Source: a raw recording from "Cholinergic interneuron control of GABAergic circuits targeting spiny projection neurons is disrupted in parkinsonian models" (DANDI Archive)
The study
The authors ask how cholinergic interneurons, which release acetylcholine, influence GABAergic circuits targeting spiny projection neurons in the mouse striatum, and compare healthy mice with Parkinson's disease models.

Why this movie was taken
It is one of many repeated trials imaging electrically evoked acetylcholine release in control and Parkinson's-model mice, not chosen for what it shows. This is a Parkinson's-model male C57BL/6 mouse (mouse 2 of its group, slice 4, field 1, trial 2; file keywords include dopamine depletion). A 280 µm sagittal slice was imaged by two-photon microscopy (920 nm). GRAB-ACh3.0 is a membrane sensor that brightens on binding extracellular acetylcholine. Left: fluorescence, fixed contrast. Right: dF/F against the 3 s before the pulse, -20% (black) to +150% (white). The field is a disc 50 µm across (0.13 µm raw pixels, enlarged 3x); black corners and central dot are unscanned. There are 207 frames over 10.58 s, about 51 ms apart. One electrical pulse, from a bipolar electrode outside the field, is logged at 4.95 s (about frame 97). Three-frame smoothing blurs timing slightly; spatial smoothing, stronger at right, blurs detail; fine flicker is photon noise; motion and bleaching are uncorrected.

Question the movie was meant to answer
Does sensor fluorescence change around a single electrical pulse in this slice and, if so, when, where and for how long?

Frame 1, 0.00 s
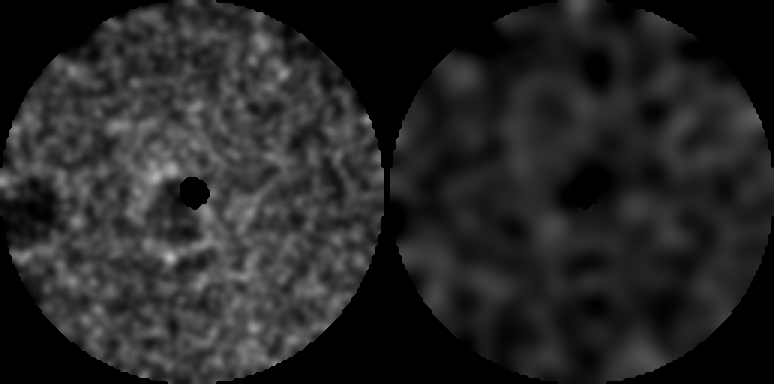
This is striatal neuropil, a dense mesh of spiny projection neuron dendrites, cholinergic interneuron axons and other fibres. Membranes carrying GRAB-ACh3.0 give a grainy signal across the field, because their processes are too fine to resolve here. Two dark hollows 7-8 µm across, one near the centre with a partly brighter rim and one at the edge, are probably cell bodies whose interiors lack the membrane sensor; their identity cannot be told.

Cholinergic interneurons are few, but their axons branch very widely. In other work they fire spontaneously in slices, and each spike releases acetylcholine that acetylcholinesterase clears quickly, while muscarinic M2/M4 autoreceptors restrain further release. Dopamine normally inhibits these neurons through D2 receptors, so dopamine depletion may alter release, its restraint or the interneurons' firing. The coming pulse should excite nearby axons, and the sensor will report how much acetylcholine reaches these membranes, and for how long.

For now the slice is unstimulated, almost 5 s before the pulse. dF/F lies near zero, with faint patches that photon noise can explain and no clear release site. Because dF/F is relative, this resting signal could include tonic acetylcholine, and it cannot reveal its absolute level.

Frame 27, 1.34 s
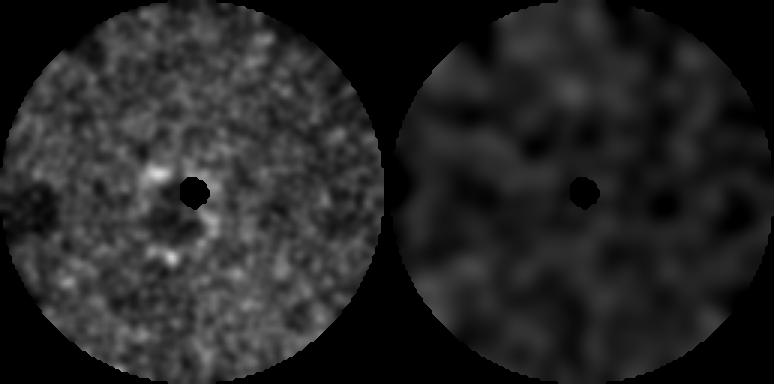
The unstimulated neuropil stays at rest, with no resolved acetylcholine transient in the 1.3 s since the recording began. The faint dF/F patches change place from one moment to the next without growing or spreading, as expected of photon noise. This stretch comes before the 3 s reference window, so dF/F near zero also means that resting fluorescence here is close to its level just before the pulse, with no obvious large drift.

Cholinergic interneurons may still be firing. Unsynchronised release from scattered axons, cleared quickly by acetylcholinesterase, could give a steady tone or events too small to rise above this noise, so a flat trace does not show silence.

The central hollow keeps bright spots at the same places on its rim, with no matching lasting dF/F rise, so they are fixed structures rather than sites of release. They could be sensor-rich surface membrane of a cell body, sensor held inside a cell, or autofluorescent granules; resting brightness alone cannot tell these apart. Together with the hollow they still suggest a soma.

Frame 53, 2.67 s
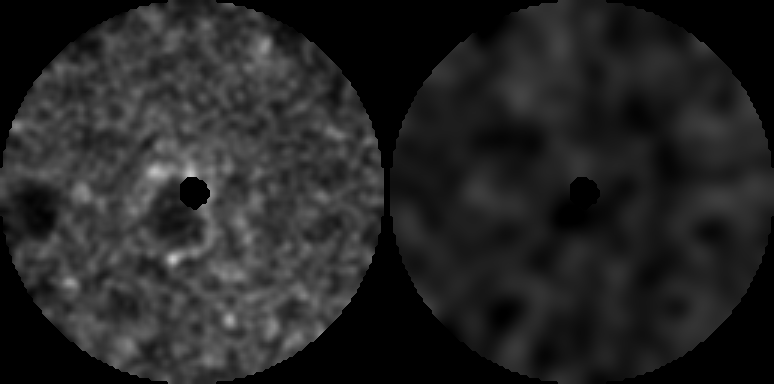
The neuropil remains at rest, and no acetylcholine transient rises above the noise between 1.34 and 2.67 s. Faint dF/F patches keep appearing in new places within a few tenths of a second, and none spreads or recurs at one site, so nothing here looks like synchronised release from the cholinergic axons. From about 1.95 s the recording is inside the reference window, so an average near zero is now partly built in. Only a departure within the window, such as a brief wave of release, would be informative, and none is visible.

The two hollows and the bright spots on the central one's rim hold their positions, so the tissue is not shifting appreciably. The dark dF/F patch over the central hollow at 2.67 s is not convincing evidence of a local fall in acetylcholine: it is brief, and a probable cell interior with little sensor gives few photons, which makes fractional noise larger there.

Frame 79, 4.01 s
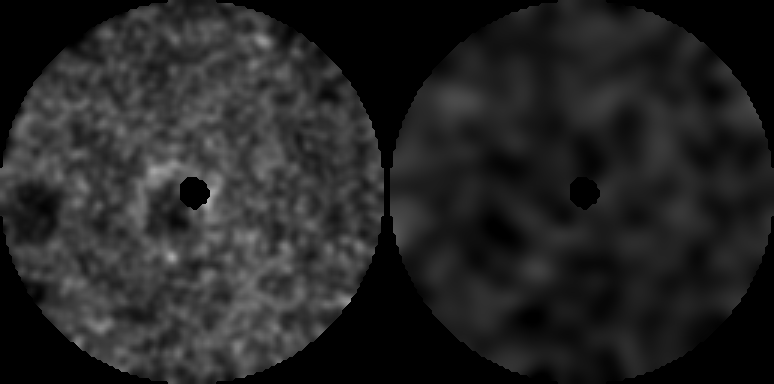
The neuropil is still at rest just under a second before the pulse, with no acetylcholine transient separable from noise between 2.67 and 4.01 s. The strongest patch, about 50% dF/F at the very margin of the field at 3.08 s, lasts only about as long as the smoothing would spread a single raw frame, so it is probably flicker. Two weaker patches of about 30% toward one side of the field, at 2.88 and 3.80 s, lie roughly 2-3 µm apart and are no stronger than flicker elsewhere. Chance can explain all of these, though a small release event from a cholinergic axon cannot be excluded.

The probable cell bodies stay in place, and the rim of the central one varies in brightness without a sustained dF/F rise, consistent with noisy sampling of a fixed bright structure. Resting fluorescence has been sinking slowly, by a little under 1% per second, as gradual bleaching would produce. The baseline is therefore steady enough that a response to the pulse should stand out if it is field-wide, or if it is stronger and longer-lasting than these patches.

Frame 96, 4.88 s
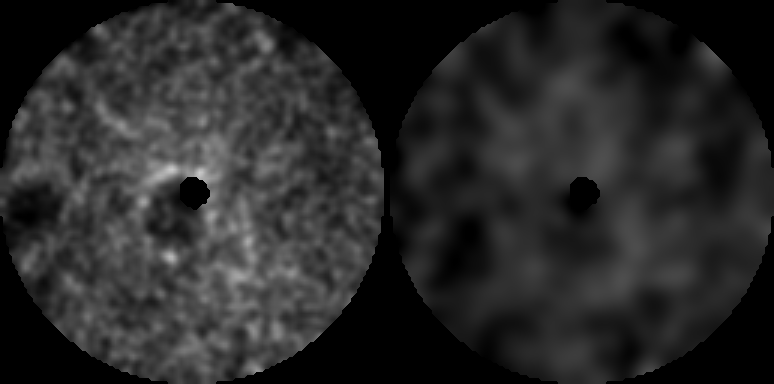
The neuropil stays at rest through 4.73 s, with only shifting noise. By 4.88 s the sensor reports a weak, broad rise, roughly 10-25% dF/F, across the middle of the field and on both sides of the central hollow, while much of the margin stays near baseline. This is wider and more coherent than the earlier patches, and raw fluorescence is slightly higher in the same region.

The rise appears just before the logged pulse, but that does not establish release ahead of stimulation. The three-frame smoothing can carry signal from the pulse frame backward, so this is probably the leading edge of evoked acetylcholine release. The central bias may partly reflect when each point was scanned relative to the pulse, so it is not yet evidence of a release site. A spontaneous event or chance fluctuation remains possible; a response that grows over the next frames would favour evoked release. The probable cell bodies have not moved, which argues against a gross tissue shift.

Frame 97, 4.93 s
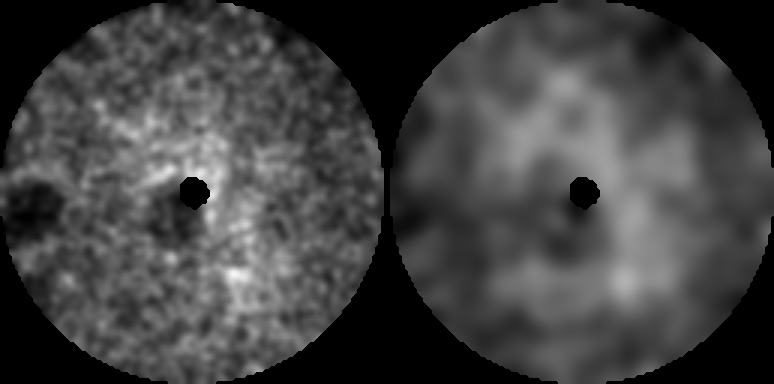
The pulse has now very probably driven cholinergic axons to release acetylcholine together. Within about 50 ms, the sensor's weak rise grows to roughly 50-80% dF/F across much of the central neuropil, peaking near 100% in one small patch, and raw fluorescence brightens in the same region. This growth strongly favours evoked release over chance, and supports reading the 4.88 s rise as its smoothed leading edge. The pulse probably excites axons directly, though recruitment through other fibres cannot be excluded.

The central cell body stays comparatively dim, around 10-30%, amid brightening neuropil, as expected if the sensor is reporting acetylcholine on membranes outside it. The margin rises less, often 15-40%. Denser release sites could explain this patchiness, but so could scan timing and noise, so the brightest patch is not yet a release site. Smoothing still mixes in pre-pulse signal, so this is probably not the peak.

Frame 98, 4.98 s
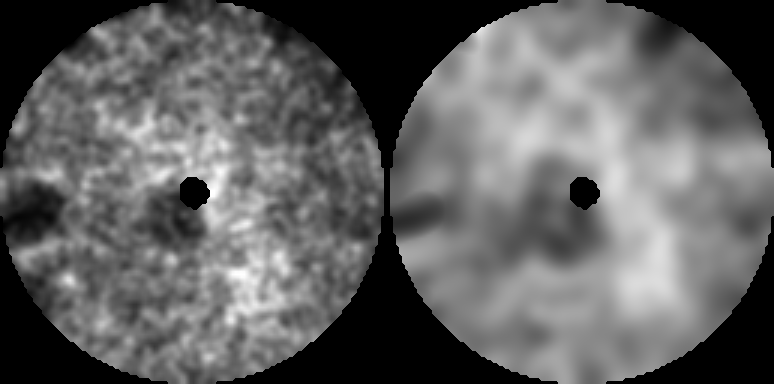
Acetylcholine released by the pulse now reaches membranes across nearly the whole field. In about 50 ms the sensor's response climbs to roughly 60-90% dF/F in most neuropil, and to 110-125% in bands beside and beyond the central cell body. Much of the margin that lagged at 4.93 s is catching up, so the earlier central bias was probably largely scan timing; the same centre-first onset appears in other recordings of this study, including one from a control mouse. Outward diffusion from the centre is less likely, because acetylcholinesterase should limit spread over such distances; many cholinergic varicosities probably released locally and nearly together.

The response is not uniform: one marginal sector stays near 30-60%. The patch that was brightest at 4.93 s is still among the brightest, which suggests a real local difference in release or sensor response, although the smoothed frames share data. Both probable cell bodies remain dim holes in the response, at about 10-40%, as expected for a membrane sensor facing extracellular transmitter. Whether this is the peak is still open.

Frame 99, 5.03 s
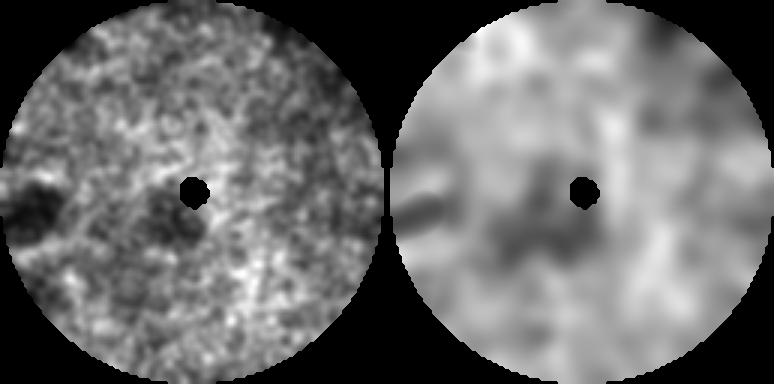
Acetylcholine binding across the field is still increasing, but the rise is slowing and probably nearing its peak. Most neuropil now reads roughly 75-100% dF/F. The largest gain is in the sector that was moderate at 4.98 s, where patches near the margin reach about 130-145%, while the bands beside and beyond the central cell body hold near 110-130%. Part of this catch-up may come from smoothing and scan timing, so it need not mean that transmitter is spreading.

Release from the axons may already be over: in other work GRAB-ACh3.0 takes about a tenth of a second to respond fully, so the signal can climb after a brief release while acetylcholinesterase is already clearing transmitter.

The persistence of the bands, and of the weak opposite marginal sector at about 35-70%, makes real local differences in release or sensor response more likely. Both probable cell bodies stay comparatively dim, while a strip of membrane beside the edge cell brightens to about 110%.

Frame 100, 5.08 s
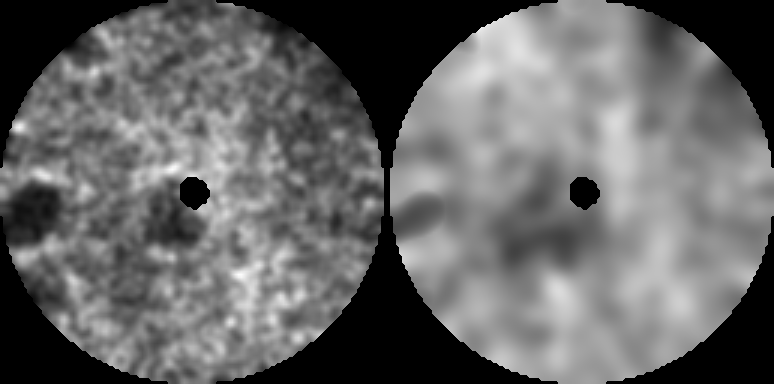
Acetylcholine has begun to come off the sensor faster than it binds, about 0.13 s after the logged pulse. The field average slips from about 86% dF/F at 5.03 s to 79%, most neuropil now reads 70-95%, the bands beside and beyond the central cell body ease from about 110-130% to 90-115%, and the marginal patches that were strongest at 5.03 s also soften. One patch near the central cell rises to about 125%, but a single local gain is within flicker.

Release is therefore probably no longer outpacing acetylcholine's removal. Acetylcholinesterase may already have cleared much of the transmitter, since sensor unbinding adds a lag that would hide a faster fall.

The bands and the weak sector, near 35-70%, persist, supporting real local differences. The low-response zone at the central cell is about 14 µm across, larger than its hollow. Resting fluorescence just outside the hollow is no lower than in other neuropil, so absence of labelled tissue does not explain the zone; less acetylcholine there, or fluorescence that cannot respond to it, would fit better.

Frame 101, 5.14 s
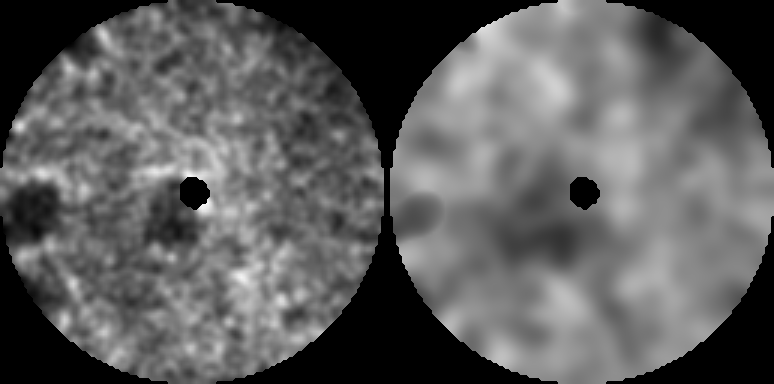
Acetylcholine keeps leaving the sensor about 0.19 s after the logged pulse, and the fall is now unmistakable. The field average drops from about 79% to 68% dF/F, most neuropil eases to 55-80%, and the bands beside and beyond the central cell body drop to about 75-100%. The dimming occurs in most regions at once and is larger than the previous step, so the smoothed peak was near 5.03 s. One small patch in the sector that peaked then brightens to about 115-120%, but it is isolated and within flicker, so it is not evidence of fresh release.

Acetylcholinesterase is probably removing transmitter after a brief release, with the fluorescence lagging as the sensor unbinds. In other mouse striatal slices, a drug that inhibits this enzyme prolongs the GRAB-ACh3.0 response to a single pulse without changing its peak (PMC13449880). Bleaching is unlikely to cause so quick a fall when the baseline sank only slowly. Autoreceptor restraint is not needed to explain it, since a single pulse's release ends by itself. The weak marginal sector and both probable cell bodies stay low, so the response fades without an obvious change in its spatial pattern.

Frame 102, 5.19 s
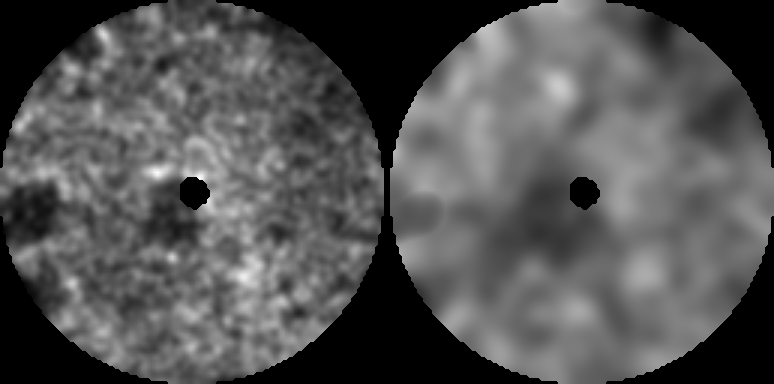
Acetylcholine continues to leave the sensor across the field about 0.24 s after the logged pulse. Most neuropil eases from roughly 55-80% to 45-70% dF/F, and the bands beside and beyond the central cell body fall to about 55-85%. A third consecutive broad drop, of about 12 points in the field average, makes real decay very likely, although smoothed frames share data. Acetylcholinesterase is probably outpacing any remaining release, with sensor unbinding adding to the lag.

The fall is uneven. The darkest parts of the weak marginal sector and the zone around the central cell are now near 15-25%, so that low zone looks broader as neighbouring membranes dim. Small patches elsewhere stay near 90-115%, including the one noted at 5.14 s. Its persistence makes it slightly less likely to be pure flicker, but shared frames could carry it over, so slower local clearance or renewed release is not established.

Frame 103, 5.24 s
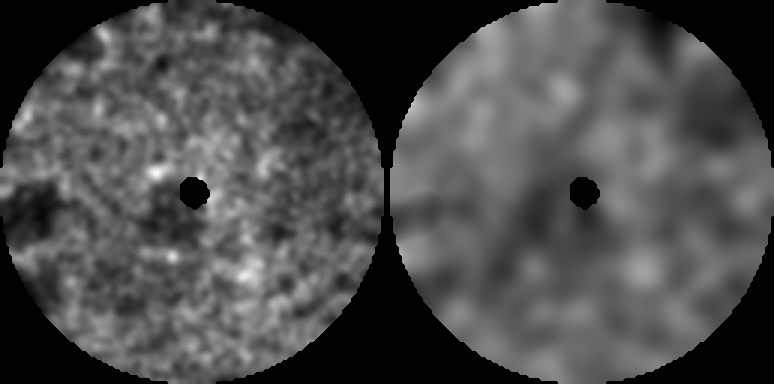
Acetylcholine keeps coming off the sensor about 0.29 s after the logged pulse, and much of the neuropil falls from roughly 45-70% to 40-60% dF/F, so the field average is now just over half its peak. This smoothed frame shares no raw frames with the one at 5.08 s, when most neuropil read 70-95%, so the decay cannot be a carry-over from smoothing. Acetylcholinesterase is probably lowering free transmitter after a brief release; because the fluorescence reflects both clearance and unbinding, this fall alone does not measure how quickly transmitter is cleared.

The small patch that brightened at 5.14 s drops from about 115% to 85-90%, so it now gives little support for renewed release. A few patches still read about 75-85%, within the range that noise could produce. The weak marginal sector stays low, at about 10-25% in its main part, and the central cell body remains dim. The tissue is still well above baseline, so recovery is incomplete.

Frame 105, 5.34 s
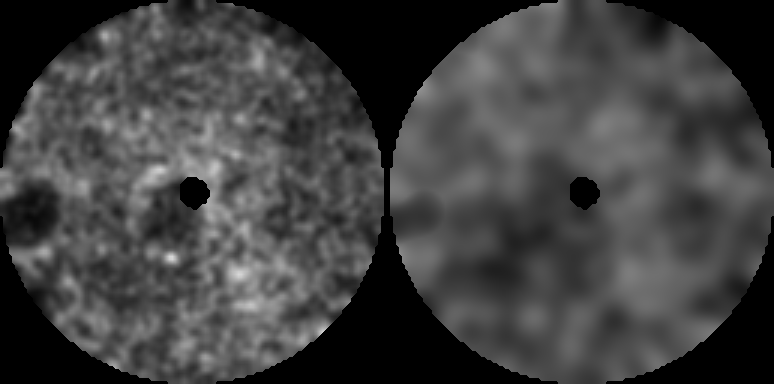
Acetylcholine is still coming off the sensor, but the loss is slowing. By about 0.39 s after the logged pulse, most neuropil has eased from roughly 40-60% to 25-45% dF/F, and the field average is a little under two-fifths of its peak. It lost about 14 points in 0.1 s, against 9 points in the preceding 0.05 s. A fall that shrinks with the remaining signal is what sensor unbinding would produce once acetylcholinesterase has removed most free transmitter, but declining acetylcholine itself could give the same shape.

The isolated patch still near 85-90% at 5.24 s sinks into its surroundings, so it was probably flicker or a brief fluctuation rather than sustained release. Neuropil beside the central cell, away from the weak marginal sector, now falls to about 5-20%, close to baseline before its neighbours. The broader zone there keeps about a third of its own peak, much as the whole field does, so a smaller local response explains this better than faster clearance. Both probable cell bodies stay in place, so tissue movement does not explain the fall.

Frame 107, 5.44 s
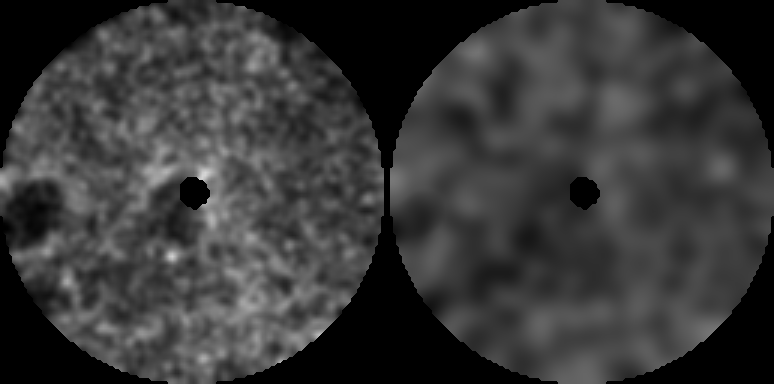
Acetylcholine is still unbinding from the sensor, and about 0.49 s after the logged pulse most neuropil has eased from roughly 25-45% to 15-30% dF/F, around a quarter of the peak. The field average lost about 10 points over this tenth of a second, against 14 over the previous one, so the decline keeps shrinking with the remaining signal, as expected when acetylcholinesterase is removing transmitter and little is being added. Nothing rebounds across the field, which gives no sign of a second wave of release from the cholinergic axons, although weak, scattered release would be hidden.

The low zone beside the central cell body persists at about 0-20%, so it is more likely a real local difference, though smoothing still shares some raw data with 5.34 s. Because it already lagged near the peak, a smaller response is a simpler explanation than faster clearance. New near-baseline spots also appear in previously brighter neuropil; at this signal level, flicker can produce them. Both cell bodies hold their positions, and recovery remains incomplete.

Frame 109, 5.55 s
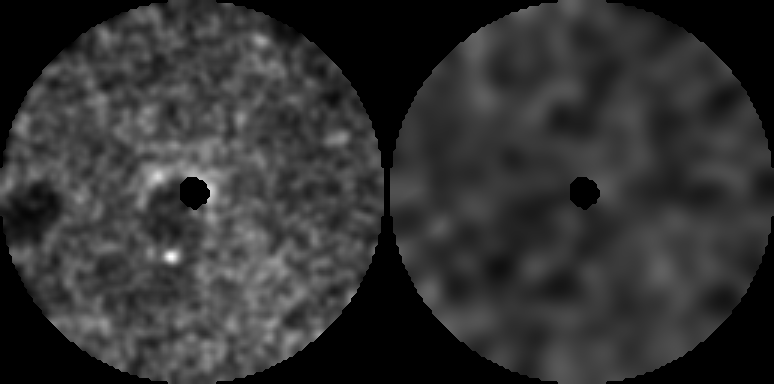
Acetylcholine keeps coming off the sensor, and about 0.60 s after the logged pulse most neuropil has eased from roughly 15-30% to 10-25% dF/F, perhaps a fifth of the peak. Raw fluorescence dims broadly as well. The steps keep shrinking, which fits sensor unbinding with little free transmitter left, but local flicker is now comparable to the remaining signal, so a weak tail of release could not be distinguished from slow unbinding.

The low zone near the central cell body still contains spots around 0%. This frame shares no raw frames with 5.34 s, so smoothing alone cannot explain its persistence, although its exact outline shifts and its contrast with neighbouring membranes is fading. New dark spots in other neuropil are no more than flicker.

A bright spot beside the central cell stands out more in raw fluorescence without a matching dF/F rise. The same spot barely brightened near the peak, about 8% while neighbouring neuropil rose by more than half, so it is not a release site and probably not surface membrane rich in working sensor; sensor held inside a cell or an autofluorescent granule would fit better. The neuropil is nearing baseline but has not fully recovered.

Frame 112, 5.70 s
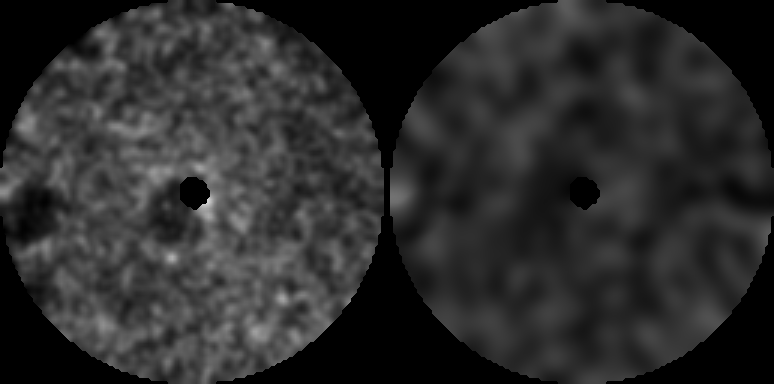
Acetylcholine's remaining hold on the sensor is now small. About 0.75 s after the logged pulse, most neuropil has slipped from roughly 10-25% to 0-20% dF/F, and the field average is about a tenth of its peak. Locally this loss is close to flicker, but the field average falls clearly, from about 16% to 9%, and this frame shares no raw frames with 5.55 s, so it fits the tail of the decay. Acetylcholinesterase has probably already cleared most of the evoked transmitter, although a faint residual release would be invisible.

The low zone around the central cell barely differs from neighbouring neuropil, as expected if it had responded less and the rest has now caught up in returning to baseline. A patch beside the edge cell averages 40-50% from 5.60 s, with its brightest point near 55-65%, but its marginal position, low resting fluorescence and shared smoothing make it weak evidence for renewed release. The bright spot beside the central cell dims without moving, consistent with noisy sampling of a fixed structure.

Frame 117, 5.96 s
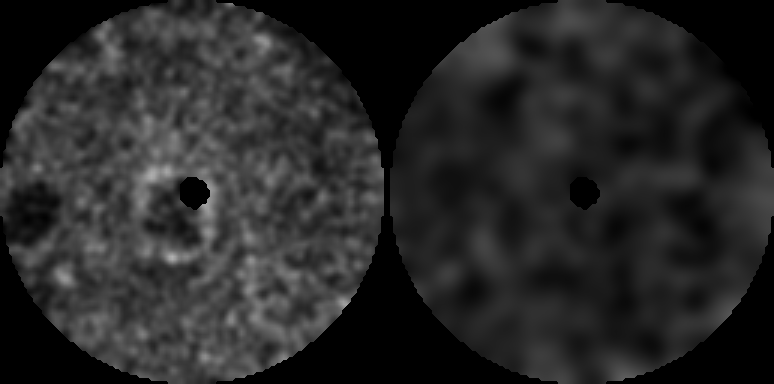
The evoked acetylcholine signal has almost run its course: about 1.0 s after the logged pulse, most neuropil lies within roughly -10 to +15% dF/F, close to its pre-pulse level. The remaining fall from 5.70 s is small and gradual, and fits the last sensor unbinding after acetylcholinesterase has cleared the evoked transmitter. A residue of a few percent would be lost in flicker, and so would any modest dip below baseline from a pause in tonic cholinergic firing.

The patch beside the edge cell at 5.70 s fades within about 0.1 s, so it gives no support for renewed release. Faint marginal patches near 20% are similarly weak evidence.

The central cell's rim now looks like a more complete ring, about 10-12 µm across, without a matching dF/F rise. This strengthens the soma reading. Its size would suit a spiny projection neuron, but an off-centre slice through a larger cell could look the same. Noise or a slight focus change could explain why the ring is clearer now.

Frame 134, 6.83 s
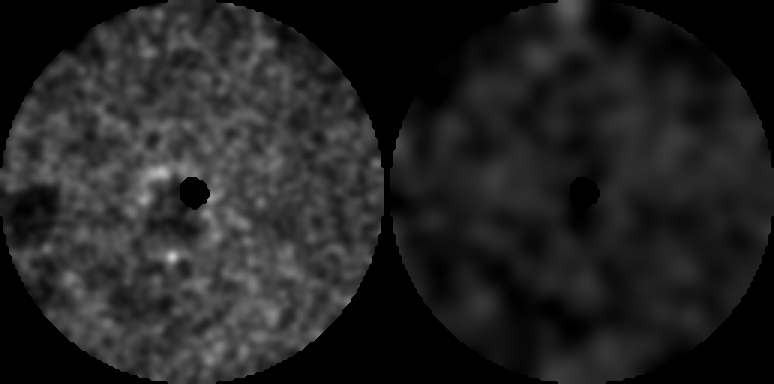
The neuropil has returned to rest. From 5.96 to 6.83 s, about 1.0 to 1.9 s after the logged pulse, the sensor settles to its pre-pulse level, so the evoked acetylcholine signal was essentially over by about 1 s. Most tissue reads roughly -15 to +10% dF/F, and the faint patches change place from one moment to the next. One patch at the very margin reaches about 45% at 6.78 s and 40% at 6.83 s. It lasts no longer than smoothing could spread one noisy raw frame, and similar flickers occurred at this margin before the pulse, so it does not show renewed release.

In other work, cholinergic interneurons can pause and then fire in rebound after strong input. The field average shows no dip or second rise larger than about 2% dF/F beyond its slow downward drift. A smaller or local change in tonic release would be missed, and the sensor cannot show their spikes directly.

The central cell's rim varies between a near-complete ring and separate bright spots that stay in place. Noise therefore explains the clearer ring at 5.96 s better than a focus change.

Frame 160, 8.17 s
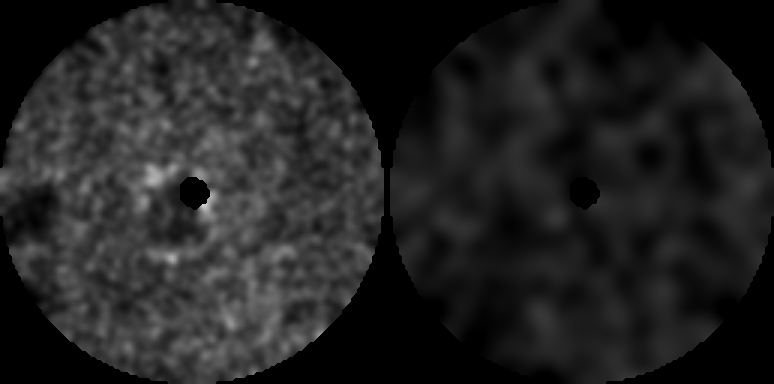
The neuropil stays at rest from 6.83 to 8.17 s, about 1.9 to 3.2 s after the logged pulse, with no second wave of acetylcholine. Most tissue reads about -15 to +10% dF/F, and the brighter and darker patches change shape and place between sampled moments. Dark patches over and around the edge cell at 7.70 s are gone by 7.96 s, so they do not indicate a local loss of transmitter.

The field average has sunk to about 2-3% below the reference level. It was already sinking at a similar pace before the pulse, so this probably continues slow bleaching or a slight focus drift rather than a fall in acetylcholine tone caused by the pulse. At less than 1% per second it is also far too slow to have caused the earlier decay. Cholinergic interneurons may have resumed or continued tonic firing, with acetylcholinesterase keeping its effect steady, but scattered spikes would be lost in this noise. The central cell's rim spots and both hollows hold their positions, so the tissue shows no sideways shift.

